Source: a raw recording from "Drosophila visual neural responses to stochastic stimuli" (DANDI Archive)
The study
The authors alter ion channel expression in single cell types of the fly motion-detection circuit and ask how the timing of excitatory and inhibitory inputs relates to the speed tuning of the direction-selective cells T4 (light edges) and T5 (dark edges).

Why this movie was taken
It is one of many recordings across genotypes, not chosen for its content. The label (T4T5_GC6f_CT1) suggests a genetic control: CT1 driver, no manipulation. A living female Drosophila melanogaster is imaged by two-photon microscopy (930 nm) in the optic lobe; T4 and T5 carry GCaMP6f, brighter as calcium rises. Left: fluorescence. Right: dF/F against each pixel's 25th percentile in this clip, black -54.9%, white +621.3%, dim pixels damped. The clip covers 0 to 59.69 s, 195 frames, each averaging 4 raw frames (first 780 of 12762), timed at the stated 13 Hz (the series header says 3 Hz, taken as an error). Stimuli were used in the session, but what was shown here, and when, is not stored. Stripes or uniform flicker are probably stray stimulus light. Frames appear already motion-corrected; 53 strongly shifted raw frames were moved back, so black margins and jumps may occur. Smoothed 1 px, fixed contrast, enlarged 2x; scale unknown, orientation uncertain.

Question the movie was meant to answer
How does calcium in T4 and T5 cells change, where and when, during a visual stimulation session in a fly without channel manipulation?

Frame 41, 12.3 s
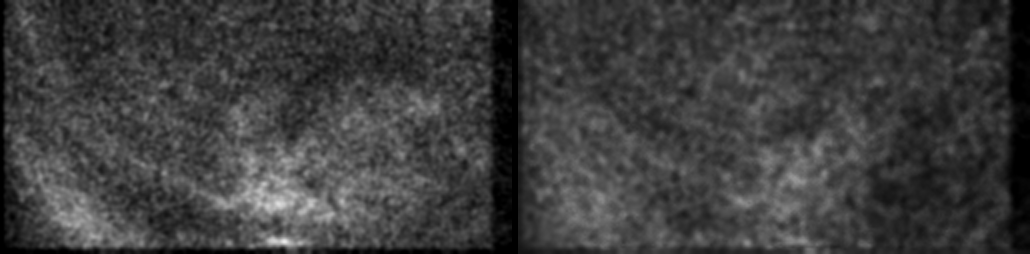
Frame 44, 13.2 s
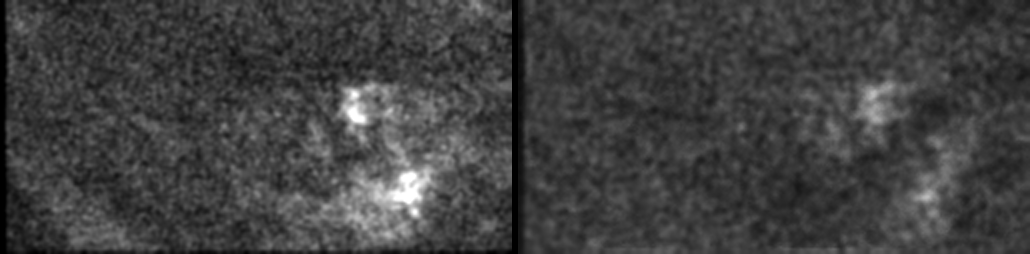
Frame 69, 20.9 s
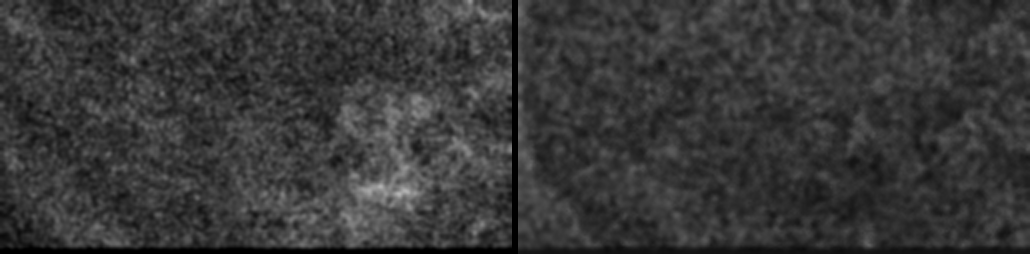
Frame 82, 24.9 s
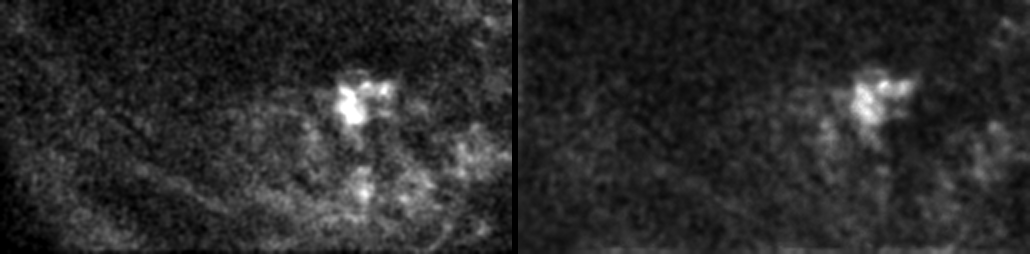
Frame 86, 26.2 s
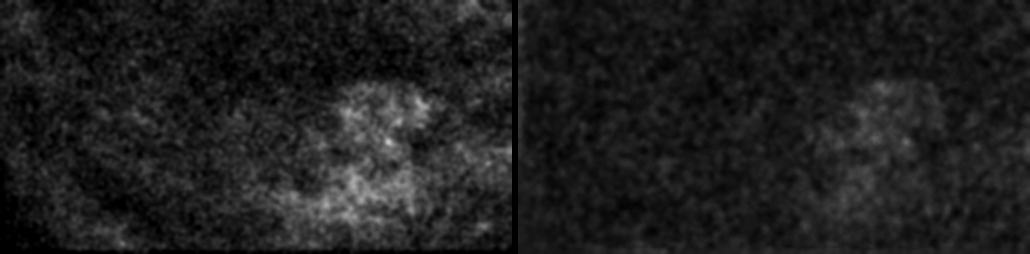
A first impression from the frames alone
Four calcium waves cross the array, and their order of activation reverses between the first two and the last two. Frames show sites active in the order distant neuropil, patch surroundings, patch edge at 11.4-13.8 s and, less completely, at 23.4-26.2 s. The order is tissue edge, upper cluster, arbor, distant neuropil at 33.2-35.4 s and, more weakly, at 45.2-47.4 s. Optic-lobe retinotopy (established) makes edges moving in two opposite directions the simplest inference, with light edges for waves 1 and 3 and dark edges for 2 and 4, judged from stray light. The clip would then contain a near-complete direction by polarity set.

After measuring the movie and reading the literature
Edges sweeping back and forth drive fly neurons
Activity in a fly's motion-sensing cells crosses the imaged tissue one way and later the other way, and this reversal appears at nearly the same moments in six of six flies, as expected if bright and dark edges swept the screens in one direction and then back.

The decisive check, comparison with the stimulus log, cannot be run because no log is stored. The cause is therefore inferred.

T4 and T5 cells form an ordered map of visual space. An edge crossing the view should excite them in sequence, and an edge coming back in reverse sequence. The movie fits that. In the first two waves activity passes from the distant neuropil at left to the cluster and tissue edge at right; in the third it runs back (time against x: +0.75, +0.69, -0.69). At shared blocks waves 1 and 3 are reversed (rho -0.84, 171 blocks, p 0.020 against smooth random maps). The other five pairs have the expected sign but do not beat that null in this movie (p 0.09-0.51). Wave 4 is sparse.

The wider set carries the argument. Waves 1 and 3 are reversed in sign in 6 of 6 movies, 3 of 6 above the null; 27 of 27 testable wave pairs have the expected sign, 8 of 27 individually significant. Clock windows are shared, while image direction differs between flies. Times at one site sum to 46.8-47.5 s for waves 1 and 3 in 5 of 6 movies, the sixth giving 45.3 s; waves 1 and 2 differ by 12.0-12.5 s in 5 of 5 testable. Stray light rises with waves 1 and 3 and falls with 2 and 4, clearly in three flies.

Could processing have produced it? Registration did not: the reversal is there without it (-0.88) and in the change panel (-0.67). Averaging four raw frames limits timing to 0.31 s, against waves of about 2 s. Offset subtraction is needed (-0.19 without it), as expected when every block carries the same light ramp. Frame shifting did create one false feature, in frame 149, and dropping the shifted frames weakens waves 1-3 to -0.60 and 1-2 to +0.14. The clip is the first 780 of 12762 raw frames, so nothing is claimed about later stimuli.

I put opposite light and dark edge sweeps at about 90%. T4 versus T5 assignment and screen direction are untested.

The finding is ordinary. The source paper could not be read. The nearest opened paper, PMC8769539, already separates T4/T5 cells by their response timing to moving ON and OFF edges, and PMC13211874 begins its T4/T5 recordings with such edges. What is left is practical: the unlogged first minute of these six files can be read from the pixels.

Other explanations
1. Brain movement or focus shift, about 4%. For: several wave frames are shifted (40-42, 114-116, 149), and dropping them weakens the result (waves 1-3 to -0.60, 1-2 to +0.14), although those frames also hold much of waves 1 and 3. Against: the reversal is the same with and without registration (-0.84, -0.88) and occurs in rec_15982703, 90th percentile shift 1-2 px.

2. Stray light or its subtraction, about 2%. For: the result depends on subtraction (-0.19 without it). Against: a uniform offset cannot order sites; without subtraction every block instead follows the ramp. Responses have cellular texture and end while the light stays high.

3. A spontaneous travelling wave, under 1%. Against: same clock windows in six flies.

4. Another moving stimulus (bar, grating revealed by an edge), about 3%. Against: stray light steps up, holds for roughly 5-7 s and steps down.

5. Waves 3 and 4 on another axis, e.g. vertical, about 1%. Against: the time-sum rule at shared sites, in 5 of 6 movies.

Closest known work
Nearest opened: PMC8769539 (passages read). Same: GCaMP6f in T4/T5, ON and OFF edges in several directions, stated retinotopy, and clustering of pixels by "the timing of the response to the PD", so the dependence of response time on position is already a working tool. Differs: axon terminals; the reversal of order is not plotted in the passages read.

PMC13211874 (passages read). Same: T4/T5 recordings "always started by showing ON and OFF edges moving into four directions". Differs: another study, 20 deg/s, no travelling activity shown.

PMC10522332 (passages read). Same: 930 nm, 6-13 Hz, three screens, ROIs sorted as T4 or T5 by light versus dark edges. Differs: gratings, no wave analysis.

PMC5582866 (passages read): retinotopy and ON/OFF edges for direction selectivity; no population travel.

PMC5047565 (passages read): response maps to gratings in the lobula plate. PMC8371135 and PMC5737883 (passages read): background.

Left as new: only the timing of the unlogged stimulus in these files. No new biology.

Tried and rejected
- First offset estimate was pulled down by the dim strip in frame 149; the left columns were excluded afterwards.
- Reading edge direction from the shape of the stray-light ramps: shapes differ too little.
- Nulls: toroidal shifts and smooth random maps leave most single pairs non-significant, so no single pair except waves 1-3 is claimed for the main movie.
- Theil-Sen slopes for opposite pairs are shallower than the ideal -1 in most cases (waves 1-3 from -0.45 to -0.89; waves 2-4 from -0.17 to -0.77). Noise in both times could do this; unequal speed was not excluded.
- Weakest results: rec_15983088 waves 2-3, rho -0.24 (13 blocks) with sum 61.3 s; rec_15982703 waves 2-4, about -0.3; rec_15982544, waves 1-3 sum 45.3 s and p 0.44.
- Sham windows gave up to 24 of 300 blocks in rec_15983244 and 12 in rec_15982703, not examined further.

